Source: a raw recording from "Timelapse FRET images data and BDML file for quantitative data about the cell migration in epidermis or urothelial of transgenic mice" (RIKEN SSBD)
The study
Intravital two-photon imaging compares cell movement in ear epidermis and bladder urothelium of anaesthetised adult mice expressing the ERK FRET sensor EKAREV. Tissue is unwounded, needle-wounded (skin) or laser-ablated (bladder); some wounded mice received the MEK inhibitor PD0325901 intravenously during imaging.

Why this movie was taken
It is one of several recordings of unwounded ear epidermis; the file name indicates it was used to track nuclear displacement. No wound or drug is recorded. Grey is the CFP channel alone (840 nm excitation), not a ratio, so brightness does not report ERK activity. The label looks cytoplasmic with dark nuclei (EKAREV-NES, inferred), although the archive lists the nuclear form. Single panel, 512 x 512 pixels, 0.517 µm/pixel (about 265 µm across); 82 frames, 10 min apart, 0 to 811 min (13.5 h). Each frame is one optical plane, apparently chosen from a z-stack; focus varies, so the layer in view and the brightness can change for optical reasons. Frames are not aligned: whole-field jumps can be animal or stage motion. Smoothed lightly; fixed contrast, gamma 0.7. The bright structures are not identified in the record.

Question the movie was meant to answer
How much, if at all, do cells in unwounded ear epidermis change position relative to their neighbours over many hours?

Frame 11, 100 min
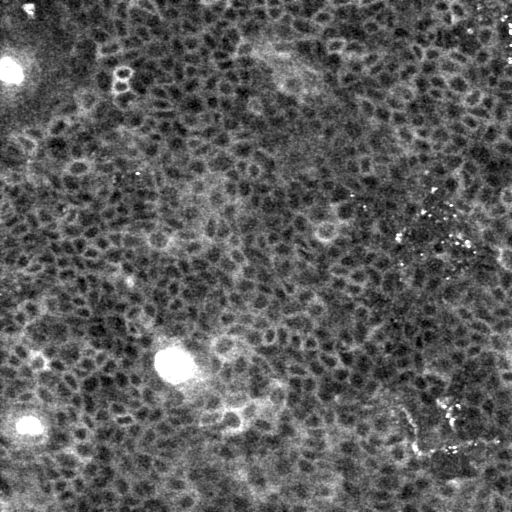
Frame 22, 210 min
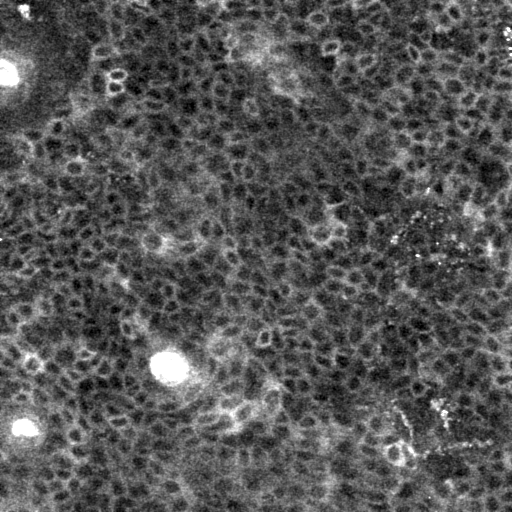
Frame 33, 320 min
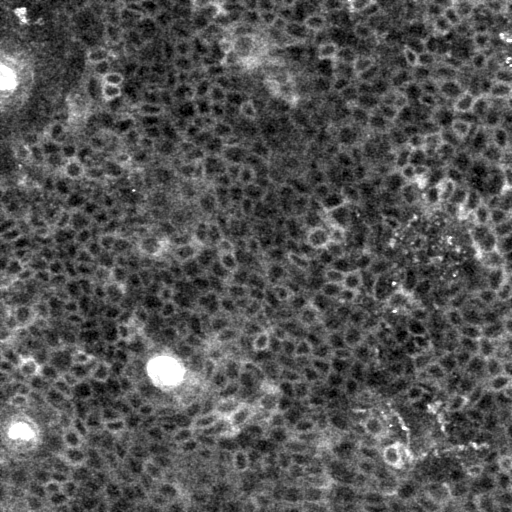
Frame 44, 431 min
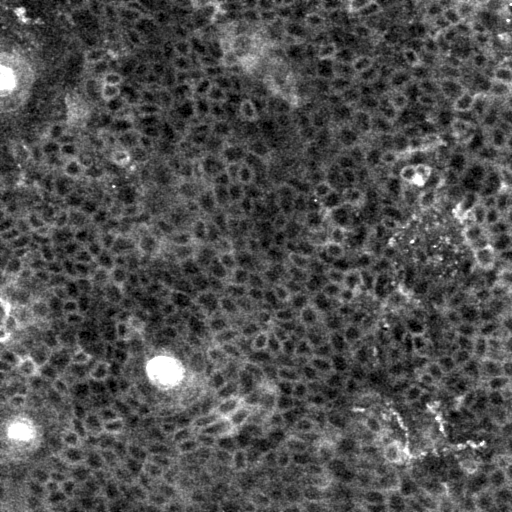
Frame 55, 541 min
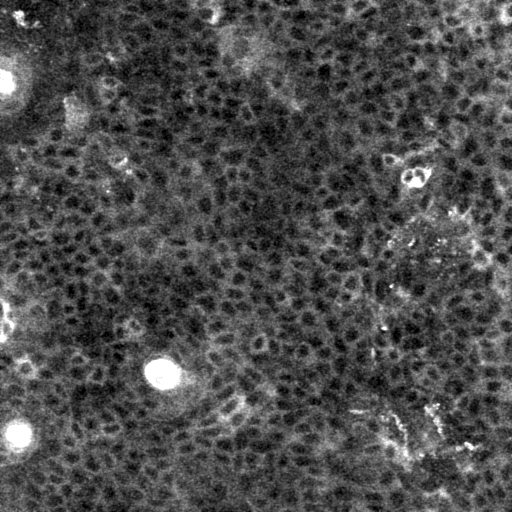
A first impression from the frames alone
Unwounded keratinocytes converge slowly and jointly on the granular patch while its granules stay put. Frames: from the earlier tracking in the notes, cells around the patch moved toward it by about 4 µm (median) between 100 and 811 min, neighbours moving alike. Tracked granules held to about 0.5 µm in the interval measured, and spacings near the central follicle held to 1–2 µm. No gap or front appeared. Established: living layers can close over departing cells without crawling, and this sheet has no recorded wound. Inference: this could be a local sink where cells are leaving or flattening, a dimple deforming slowly under unseen surface damage or imaging stress, or a plane sliding along tilted cell columns. It is the one place where the answer to the movie's question may not be 'no movement'.

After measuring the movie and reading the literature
Unwounded skin cells drift toward granule-marked spots
In one mouse-ear recording with no recorded wound, skin cells moved slowly and together for more than 11 hours toward spots marked by bright granules, while the longest-lasting granules stayed almost still.

What decides the cause cannot be tested here: there is no z-stack, collagen signal or ERK ratio. Each frame is one chosen plane, and that selection could in principle turn depth drift into apparent motion. What follows is about motion seen in the plane.

The movie asked whether resting ear skin cells change position. Over much of the field they hardly do. At both main granule sites they do, in 7 of 7 time blocks each, with no slowing over 700 minutes. Nuclear tracks give -7.2 % area change per 100 minutes at the upper patch (n=68) and -4.7 % at the lower (n=43); controls lie between -0.7 and +1.2. The 4 µm reported is matched by a summed 4.4 µm. Around the upper patch, motion fades with distance and neighbours move alike. At the lower site single tracks are less uniform: 69% of 13 moved inward at 35-55 µm. A region I had taken as a control also converged, more weakly.

Convergence follows granule density: rho -0.85 here and -0.57 in a sister movie. Yet only one of two granule sites in that sister movie converges clearly, and a third movie without visible granules shows no sink. Animals may not be independent. Long-lived granules barely move, 0.15 µm per 100 minutes against 0.7-1.0 for nuclei; shorter-lived ones drift inward weakly.

A sliding plane is unlikely but not excluded. All 35 steps are negative at each site whether the image brightens or dims, and hairs shift only about 1 µm against tissue in each half of the movie. But granules might mark dimples where the plane cuts the surface. Passive creep of such a dimple cannot be separated from active movement.

Do cells leave at these spots? Density changed by +26% and -35% at the sinks, but by about 17% in controls too, so this stays an inference. The most economical cause, resurfacing of minor superficial damage, fits the group's earlier use of depilation cream and compression, but no damage is shown in this animal.

The likely source paper could not be opened. Scratch wounds in back skin draw basal cells in at about 3 µm/h with neighbour exchange; a review gives 6 µm/h for needle wounds. Movement toward damage is known. What I did not find in print is slow, joint convergence, about 0.3-0.5 µm/h, on granule-marked spots in skin recorded as unwounded.

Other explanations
1. Optical plane sliding along tilted columns (about 13%). For: each frame is one plane chosen from a stack; layers and brightness change; granules could mark dimples where the plane cuts the surface, which would also produce the granule association. Against: long-lived granules stay in view while nuclei pass; step divergence negative in 35/35 steps at each site, alike when locally brightening or dimming (-1.08/-1.16; -0.91/-0.86), r with brightness 0.13, 0.06, -0.21, -0.29; oblique hairs shift only about 2 px (1 µm) against tissue in frames 11-53 and again in 53-81, so small depth drift is not excluded.
2. Passive creep or swelling of a dimple under the cover glass (about 20%). For: smooth field, no front. Against: whole-field drift mostly ends by frame 53 while convergence does not decay. No test here separates this from active movement.
3. Sink without injury: clustered delamination or flattening (about 18%). For: bright cells fading; a bright cell at the third site shrinks to a remnant. Against: association with granules; exits not counted.
4. Imaging damage as contributor: convergence is already -3 to -4 % in the first 100 min, so accumulated dose is not the only cause.
5. Tracking artefact from granules or noise (under 3%): dark nuclei tracked separately and synthetic nulls.

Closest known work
Nearest opened: PMC7723264, scratch wounds in back skin. Same: basal keratinocytes move toward a superficial lesion. Differs: deliberate wound, about 0.05 µm/min (3 µm/h) near the edge, neighbours exchanged, suprabasal cells nearly static. Left as new: slow joint convergence, about 0.3-0.5 µm/h, on granule-marked spots with no recorded wound.
PMC6387119 (opened): review of the likely source; needle-wounded epidermis 6 µm/h toward the wound.
PMC4337632 (opened): steady-state ear epidermis with ERK sensor; radial ERK bursts, some repeating from one spot; the searched words for convergence, displacement and delamination are absent.
PMC11671030 (opened): searched words absent. PMC5033459 (abstract only): division orientation.

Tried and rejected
Cumulative patch tracking: poor closure, replaced. Single-site framing of the first reader: rejected. One region chosen as a control turned out to converge and is reported as such. Local brightness or focus steps as driver: no useful correlation. Mounting drift: decays while convergence does not. Nuclear density as proof of cell exit: dropped, because controls change too. Ten searches of open PubMed Central found no report of convergent flow in unwounded epidermis.

